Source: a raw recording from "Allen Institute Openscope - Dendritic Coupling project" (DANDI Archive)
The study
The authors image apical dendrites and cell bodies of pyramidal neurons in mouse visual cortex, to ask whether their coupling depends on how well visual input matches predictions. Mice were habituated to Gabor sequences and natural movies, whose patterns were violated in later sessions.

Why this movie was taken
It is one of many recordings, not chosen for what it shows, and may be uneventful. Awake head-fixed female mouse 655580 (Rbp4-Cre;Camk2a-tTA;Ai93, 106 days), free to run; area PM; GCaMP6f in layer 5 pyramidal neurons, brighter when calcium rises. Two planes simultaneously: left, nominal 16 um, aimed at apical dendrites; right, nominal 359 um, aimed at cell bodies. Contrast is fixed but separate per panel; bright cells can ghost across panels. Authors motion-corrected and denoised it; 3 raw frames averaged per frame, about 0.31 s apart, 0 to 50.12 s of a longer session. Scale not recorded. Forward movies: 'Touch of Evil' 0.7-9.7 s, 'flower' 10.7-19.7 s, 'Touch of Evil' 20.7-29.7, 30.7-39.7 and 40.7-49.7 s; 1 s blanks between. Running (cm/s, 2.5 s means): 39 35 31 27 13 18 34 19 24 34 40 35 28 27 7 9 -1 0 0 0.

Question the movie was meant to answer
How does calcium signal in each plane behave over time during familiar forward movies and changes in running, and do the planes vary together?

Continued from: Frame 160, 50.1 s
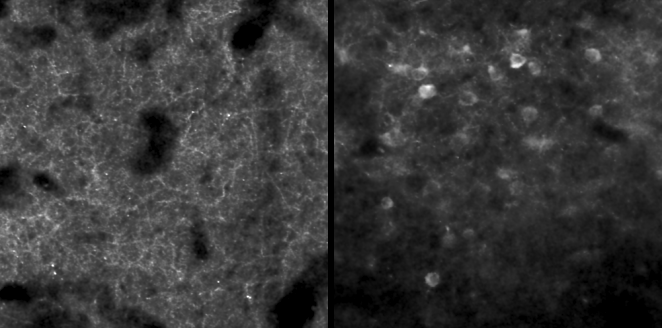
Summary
Layer 5 pyramidal neurons collect different inputs on their layer 1 tufts and near their somata. Back-propagating or dendritic spikes can link the two compartments, and GCaMP6f reports the resulting calcium entry. Here activity was sparse and passed between groups. Superficial branches filled along continuous stretches, probably through regenerative events, and lost half their signal in about 0.3 s, against about 0.6 s in somata. The groups were not new each time: a looping fork fired at 0.6-1.3, 11.0 and 20.8 s, one set of forks at 3.5, 5.7, 14.5, 20.5, 24.9 and 26.2 s, and a curved dendrite at 9.1 and 19.2 s. Somata often kept other timings: the elongated cell and several others rose at 18.0 and 27.7 s while tufts were mostly quiet. At other times both planes rose within a frame or two, as at 0.9, 11.0 and 21.1 s. From about 30 s other members took over. Both planes brightened diffusely at 39.4 s as the mouse stopped, and tufts still produced broad events at 40.7-41.0 and 49.5 s at rest.

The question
The planes vary together, but only partly. The area of active branches and of active somata correlated at zero lag (r about 0.42; the 99th percentile after shifting one in time was 0.24). The diffuse signal of the two planes correlated more strongly, though residual crosstalk, brain movement or blood-volume changes could add to that. Joint rises occurred at 0.9, 9.1, 11.0 and 21.1 s; somata were active without broad tuft events at 18.0, 27.7 and 34.0 s, and tufts fired at 41.0 s without a matching somatic surge. Such asymmetry is expected in part: in primary visual cortex about 40% of somatic events faded before the tuft, while nearly all tuft events appeared in the soma, and neither vision nor locomotion changed the coupling [PMC6974354]. Running did not set activity in any simple way: its 2.5 s means showed no clear rank correlation with either plane, and tufts paused during fast running and fired during rest. Through the first three clips, whose titles differ, the order of recruitment repeated every 10 s, the clip cycle, in both planes; it was lost in the fourth and only hinted at in the fifth, with no lateral shift of either plane. No dendrite was traced to a soma, so single-cell coupling is unanswered.

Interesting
First, soma activity matched itself about 10 and 20 s later, well above shuffled traces. The elongated cell and several small somata rose about 7-8 s after the first three onsets (near 8, 18 and 28 s), and some again at 47.6-47.9 s. Input timed by clip onset, or an internal sequence reset by it, could explain this; so could stimuli that do not correspond to the listed titles. Confidence is high in the recurrence, low in its cause. Another running session of this mouse showed the same 10 s repeat; a stationary session of this mouse and two other mice did not show it clearly. Many repeats sorted by clip and running would test it. Broad tuft events 8.3-8.8 s into the "Touch of Evil" showings mostly used different branches, so they are poor evidence for locking to content.

Second, rows of puncta brightened without a filled shaft (21.8-22.7, 34.4 s). They could be varicosities of layer 5 axons in layer 1, or clustered spines. Confidence is moderate that they differ from tuft events, low on identity. Axon-targeted GCaMP or reconstruction would decide.

Third, the elongated cell surged just after the looping fork at 11.3 and 21.1 s, but not with it at 0.9 s, and without broad tuft activity at 18.0 and 27.7 s. Shared network drive explains this more easily than parentage. Tracing the apical trunk, then correlating both sites across the session, would test it.

